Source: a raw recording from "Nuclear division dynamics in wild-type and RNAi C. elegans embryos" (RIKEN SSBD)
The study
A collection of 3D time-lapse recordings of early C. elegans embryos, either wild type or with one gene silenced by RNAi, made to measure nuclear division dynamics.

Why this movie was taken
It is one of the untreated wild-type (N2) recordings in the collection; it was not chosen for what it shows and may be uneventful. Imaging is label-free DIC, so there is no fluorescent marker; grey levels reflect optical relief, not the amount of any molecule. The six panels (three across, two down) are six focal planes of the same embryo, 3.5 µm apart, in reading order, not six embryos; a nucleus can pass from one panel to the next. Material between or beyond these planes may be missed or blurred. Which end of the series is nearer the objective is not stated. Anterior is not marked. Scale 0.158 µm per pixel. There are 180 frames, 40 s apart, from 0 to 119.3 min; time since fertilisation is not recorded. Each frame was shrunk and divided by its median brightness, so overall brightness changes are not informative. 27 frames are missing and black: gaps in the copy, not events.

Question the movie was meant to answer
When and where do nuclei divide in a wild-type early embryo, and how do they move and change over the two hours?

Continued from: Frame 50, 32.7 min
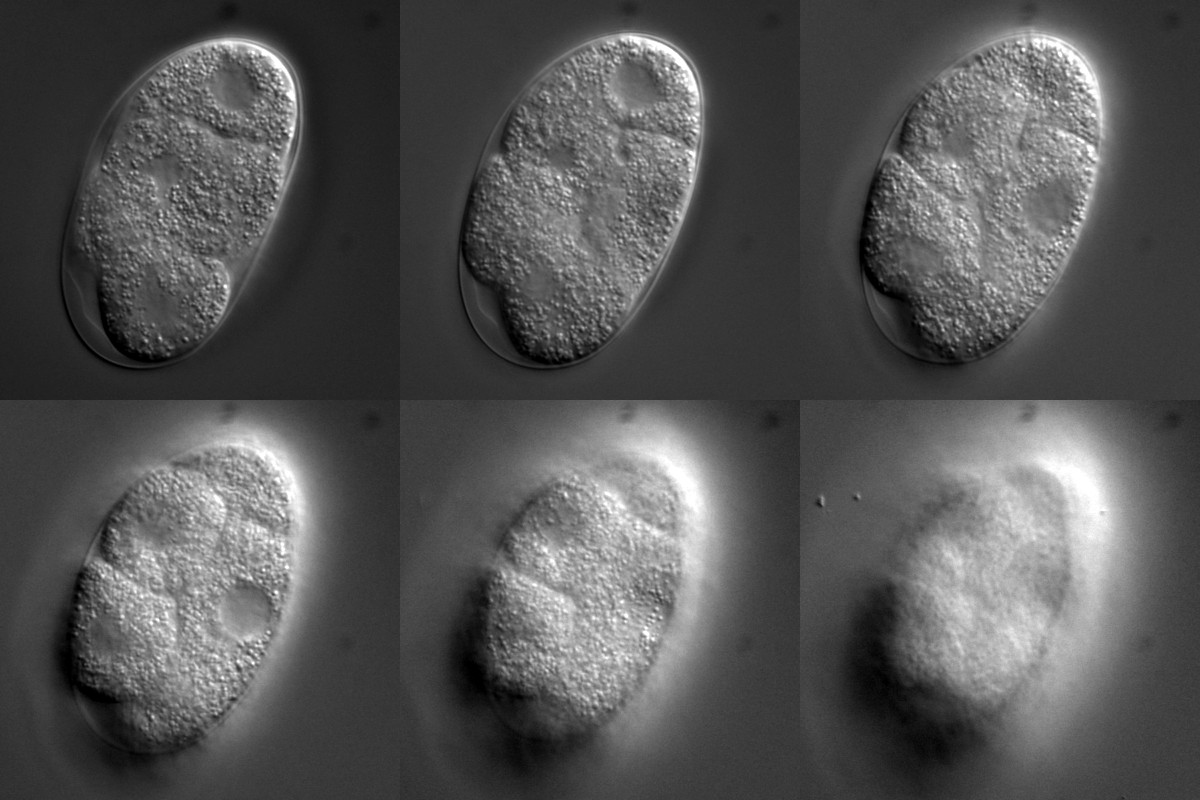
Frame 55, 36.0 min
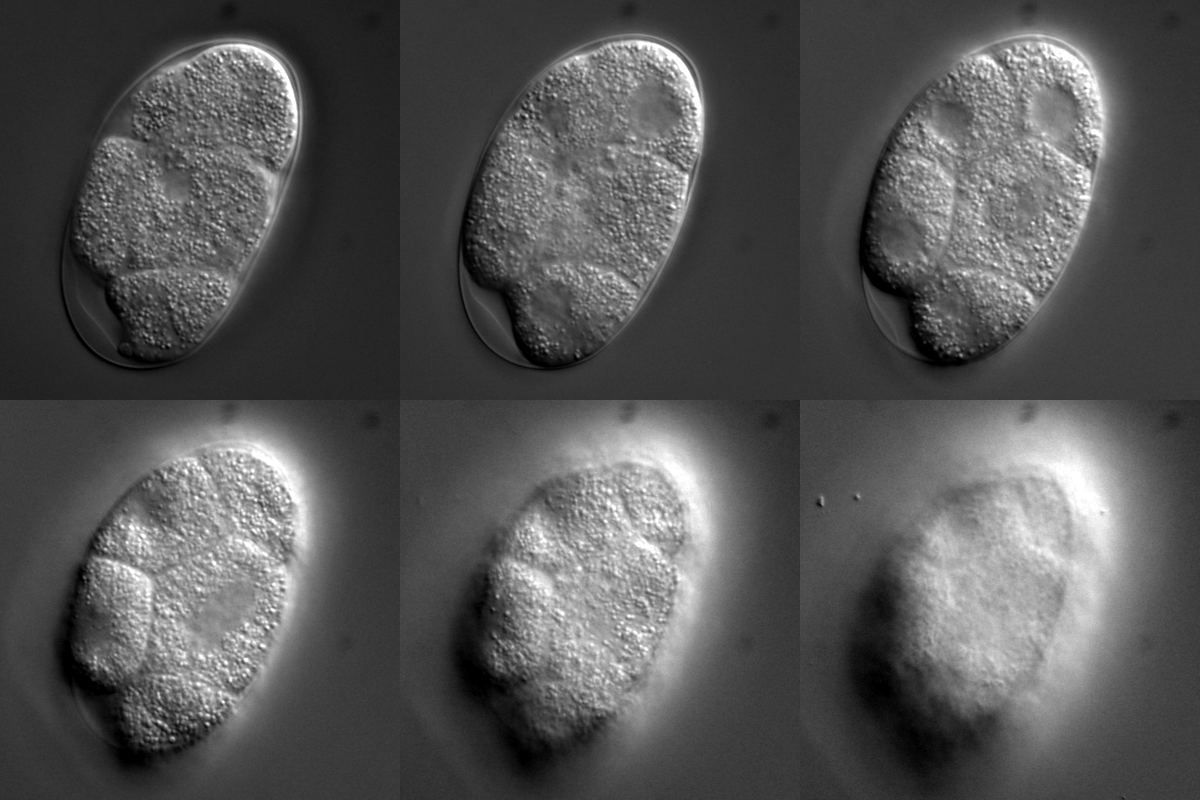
ABa and ABp have completed cytokinesis, making a six-cell embryo, and EMS has now entered mitosis while P2 still waits. By 34.7 min boundaries separate shallow anterior ABal from deeper ABar, and ABpl and ABpr now carry separate clear zones. The zones in ABar and ABpr become smooth, round discs by 35.3 min, so they are nuclei resealing and importing protein. The AB daughters keep their shallow-anterior, deep-posterior offset, supporting the chiral-skew reading.

EMS's nucleus is sharply round at 34.0 min, loses its crisp edge at 34.7 min and becomes ragged at 35.3 min, probably marking envelope breakdown roughly 3–4 min after AB's. It also shifts inward from the outer cortex, probably pulled by centrosomal microtubules. It is now a granule-poor spindle region elongated nearly anterior–posterior. In other work, P2's Wnt and MES-1/SRC-1 signals orient this spindle so that EMS yields anterior MS and posterior E; there is no furrow yet.

P2's nucleus remains round but has sunk from planes one and two into two and three, probably through centration or neighbours' reshaping.

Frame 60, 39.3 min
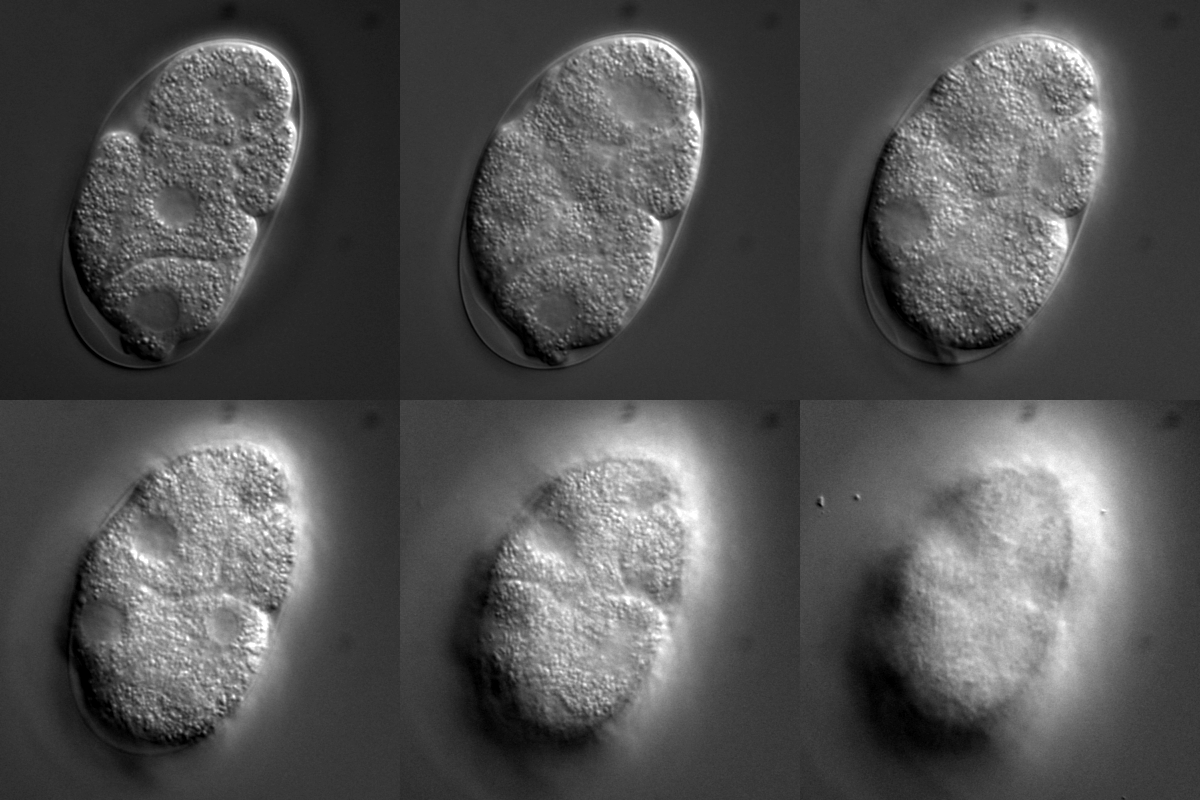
EMS has divided into anterior MS and posterior E, giving a seven-cell embryo, and P2 is now entering mitosis behind it. A shallow notch appears on EMS's outer, ventral surface at 37.3 min and is a deep furrow by 38.0 min, when a boundary also crosses plane five. MS, the daughter farther from P2, has a round nucleus in plane four near the new boundary by 38.7 min; E, which touches P2, has a less distinct nucleus in plane three. The nearly anterior–posterior spindle therefore put E beside P2. In other work, the P2 signals lower POP-1 activity in E, favouring endoderm; DIC cannot show this.

The AB daughters are in interphase. ABal's nucleus at the anterior end is sharp in planes one and two, ABpl's has enlarged in plane one, ABar's lies in planes three and four, and ABpr's has moved deeper into planes four and five near the posterior dorsal side.

P2's nucleus, at the posterior pole, has swollen and is still smooth in planes one and two at 38.7 min. At 39.3 min it is broad and its edge is no longer crisp, probably marking envelope breakdown about four minutes after EMS's. P2 has no furrow yet, so the order so far is AB daughters, then EMS, then P2.

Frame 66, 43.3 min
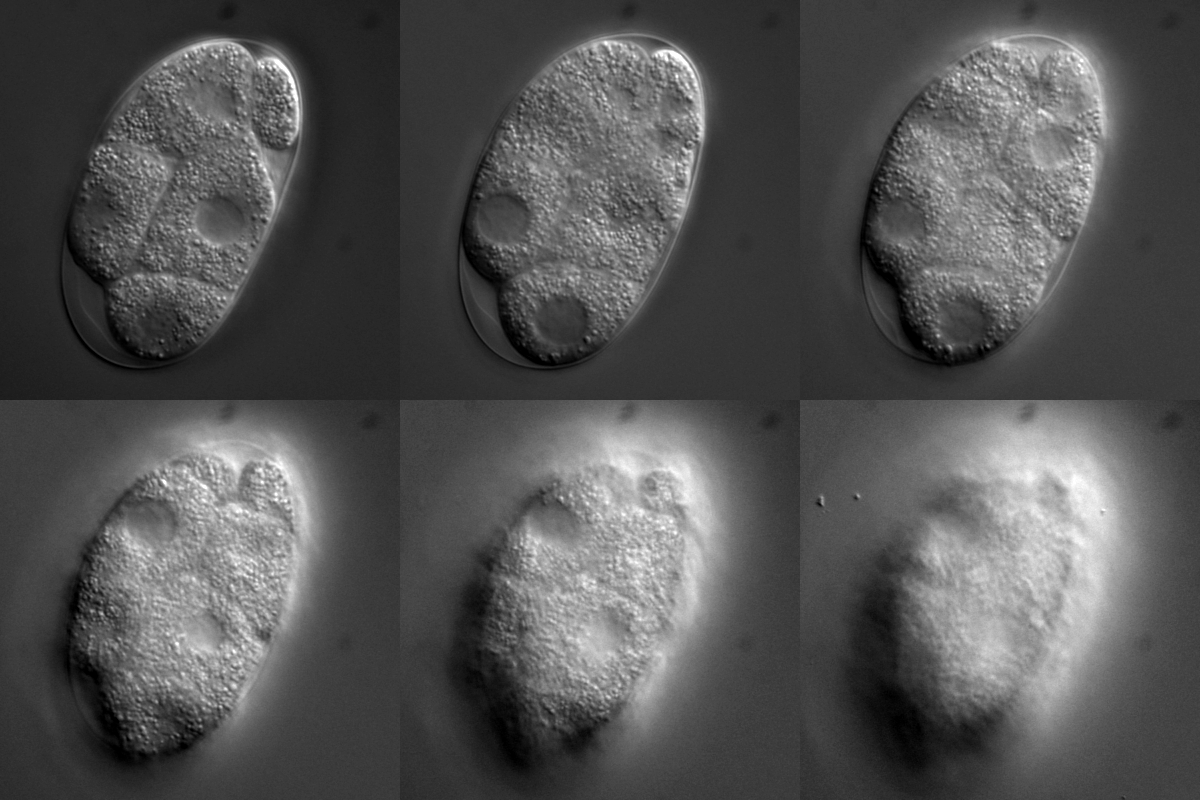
P2 has divided into C and the smaller P3, bringing the embryo to eight cells, while the AB daughters shift around one another. By 40.0 min P2's nucleus has given way to a long, granule-poor spindle lying obliquely across the cell in plane two. A notch at the posterior margin at 40.7 min has deepened into a furrow by 41.3 min, about three and a half minutes after EMS's. By 43.3 min P3 is a rounded lobe on the ventral side of the posterior end, set off by a cleft, and C beside it already holds a round nucleus in plane one. P2's slow cycle and small germline daughter fit the P lineage's unequal divisions.

ABpl's nucleus moves ventrally by about 8 µm in plane one, and its cell spreads toward the ventral margin. ABar's nucleus rises from planes three and four into planes one to three, while that of MS shifts about 3 µm inward and becomes visible deeper. Together these suggest a partial roll around the long axis. ABpr stays deep and dorsal, so the embryo is not simply turning as a block. In other work, ABpl migration and chiral actomyosin flows drive such rearrangements; a similar process is probable here.

ABal smooths its bump at the anterior pole and rounds up, deepening its notch with ABar, perhaps through rising cortical tension before mitosis. All four AB nuclei, and those of MS and E, remain intact.

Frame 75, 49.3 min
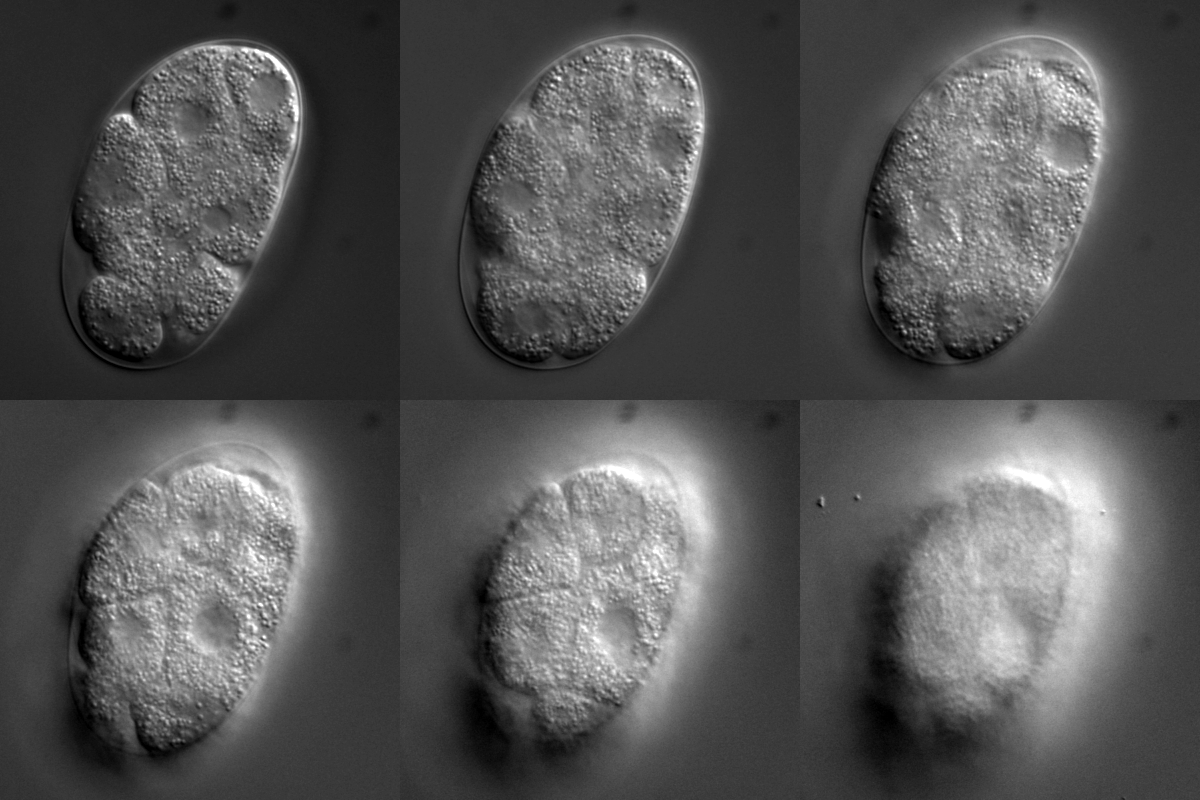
The four AB granddaughters have entered mitosis almost together, ahead of MS, E, C and P3. Nuclei of ABal, ABpl, ABar and ABpr are visible at 44.0 min and lose their outlines by 47.3 min, probably through envelope breakdown. By 49.3 min a furrow splits ABal at the anterior pole across planes one to four. ABar has given rise to a shallow nucleus in plane two and a deep one in plane four, with new boundaries in the deep planes, so at least two of the four are at or past cytokinesis. This is about 16 min after ABa and ABp divided.

Round nuclei persist in the other four cells. C's lies in plane one at the posterior dorsal side; E's is in plane three, and that of MS, farther anterior, in planes four and five. P3 now carries a clear nucleus of its own, in plane three at 44.7 min, plane two at 47.3 min and plane one now, as the cell shifts toward the shallow side. The AB cells therefore keep their shared, faster clock, while every P1 descendant waits. In other work, AB descendants divide nearly synchronously, whereas the P1 side gives lineages with different cycle times [PMC7972452].

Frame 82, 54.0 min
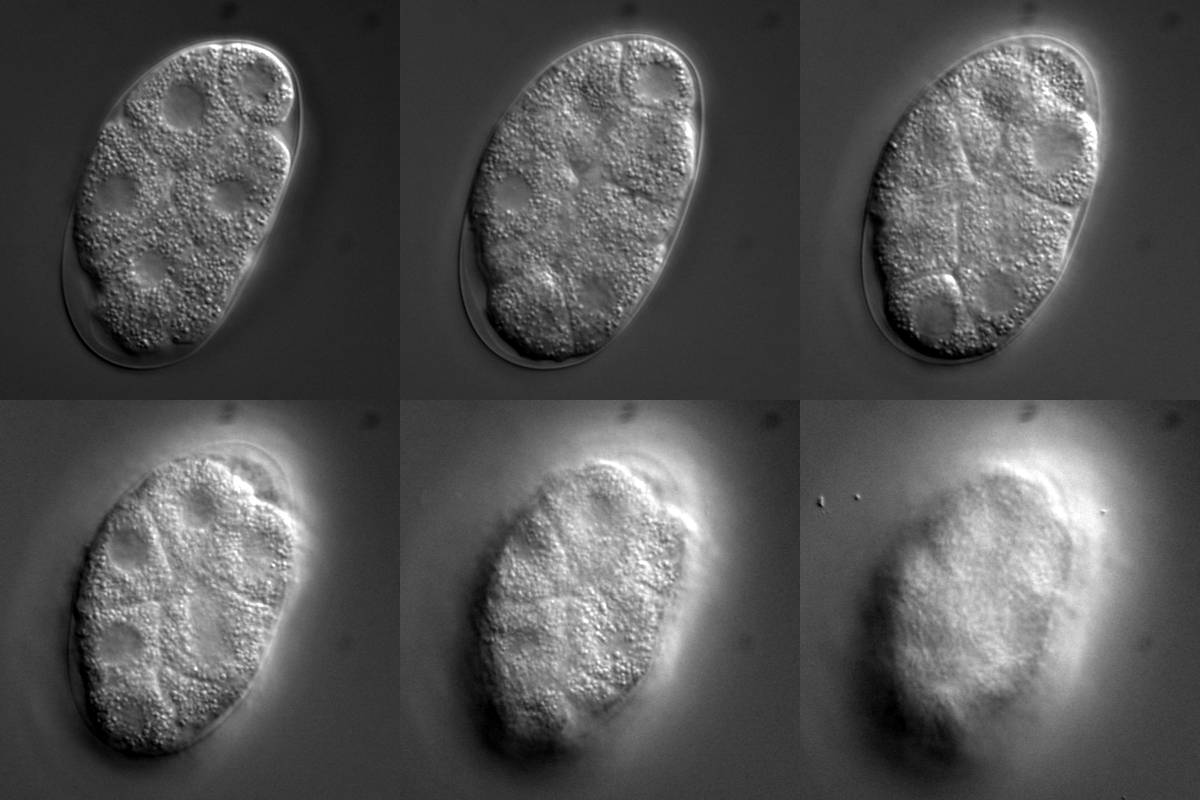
The embryo has finished the synchronous AB round begun at 47 min and is now at about twelve cells: eight AB cells plus MS, E, C and P3. By 52.0 min most daughters hold round nuclei, separated by new boundaries in planes three and four; the nuclei enlarge by 54.0 min as resealed envelopes import protein.

MS now enters mitosis. Its mid-ventral nucleus in planes four and five is sharp through 52.0 min but irregular and faint by 53.3 min, probably marking envelope breakdown about 7 min after the AB cells'. E, posterior to it in plane three, C in plane one and P3 at the posterior ventral end keep round nuclei. MS is thus the first P1 descendant of this round to follow AB, although it was born only after AB's daughters had divided.

ABal's daughters at the anterior pole also sink from planes one and two toward three, while an AB neighbour, probably from ABpl, spreads over them and the surface notches close. Cortical tension and adhesion probably drive this repacking.

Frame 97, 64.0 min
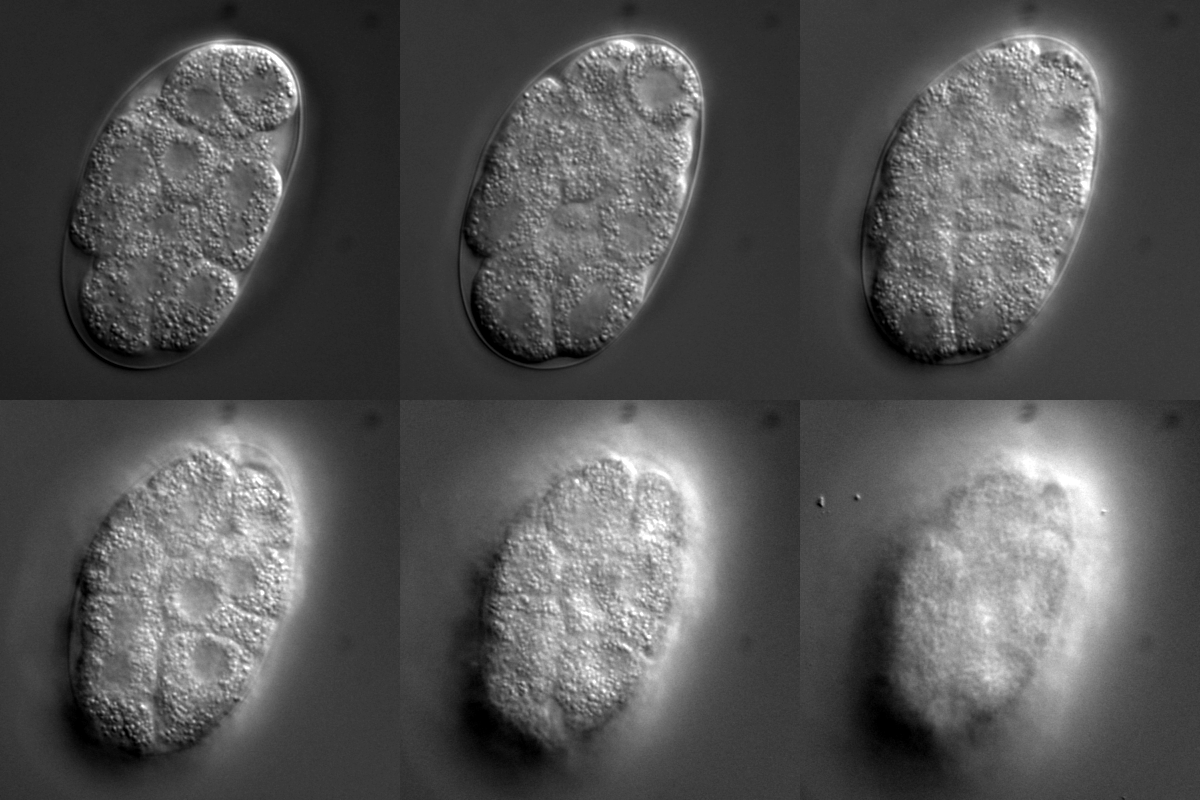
The embryo is completing the staggered divisions of its non-AB founder cells, and the AB cells are starting their next shared round. MS has a deep furrow on its outer ventral surface by 56.0 min in planes four and five. E, whose nucleus was sharp at 54.0 min, shows a notch in planes three and four by 57.3 min. C keeps a large, sharp nucleus until 57.3 min; it blurs by 58.7 min, a long spindle runs through the cell by 60.0 min, and two cells with their own nuclei, probably Ca and Cp, occupy its place by 61.3–62.6 min.

P3's nucleus stays round throughout at the posterior ventral end. The order is therefore MS, E, C, with P3 waiting, so cells nearer the germline divide later. In other work, cycle time lengthens as cells shrink, most steeply in the C and P lineages [PMC4309120]; lineage-specific regulators could add to this.

Several AB nuclei have lost their edges since 62.6 min, and some AB cells bulge with deeper notches. Together these suggest mitotic entry, with cortical tension rounding the cells, although AB furrows are not yet clear. Two ventral nuclei in plane four, probably MS daughters, remain sharp.

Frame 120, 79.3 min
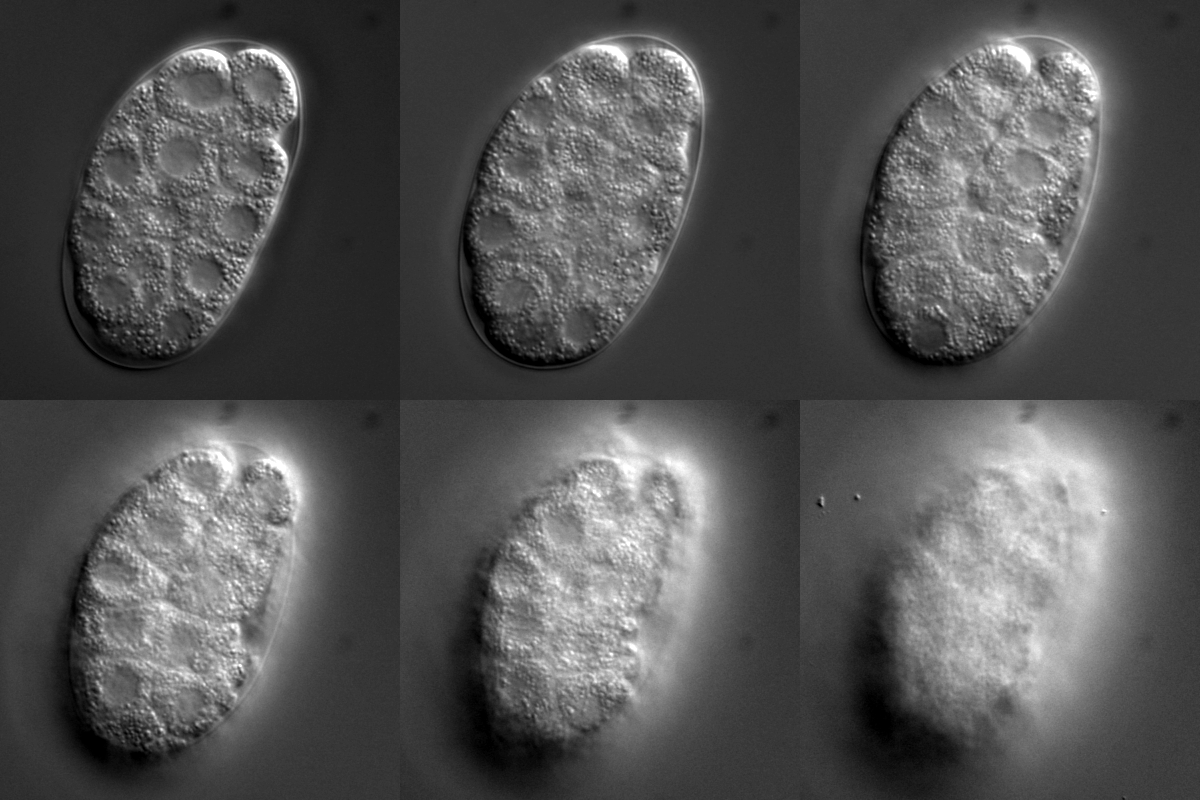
The embryo has finished the AB round that was starting at 64.0 min, and P3 and then the MS daughters have divided too, taking it to about 26 cells. Smaller cells replace the large AB pairs, and round nuclei reappear over much of the surface by 69.3 min. They are sharp now, implying resealed envelopes and renewed import, and also smaller, as expected when cleavage divides a fixed volume.

P3's nucleus, sharp in plane two at 65.3 min, is ragged by 66.0–66.6 min, just behind the AB cells. A lobe then bulges into deeper planes, and by 68.6 min it is a separate cell with its own nucleus in plane four. One daughter thus lies in plane one and the other in planes four and five; they should be D and P4, though which is which is not clear.

The two ventral cells in plane four, probably MSa and MSp, keep clear nuclei until about 72.0 min. Rounded lobes and notches appear along their outer surface by 76.0 min, probably their division, about 10 min after AB's. The larger, intact nuclei of the posterior dorsal side are probably those of Ca and Cp, still waiting.

A fluid-filled hollow opens on the ventral surface from about 72 min in planes four and five, beside the MS and E cells. In other work, Ea and Ep begin to internalise on this side at the 26-cell stage [PMC3583717]; here their nuclei have not clearly moved inward yet.

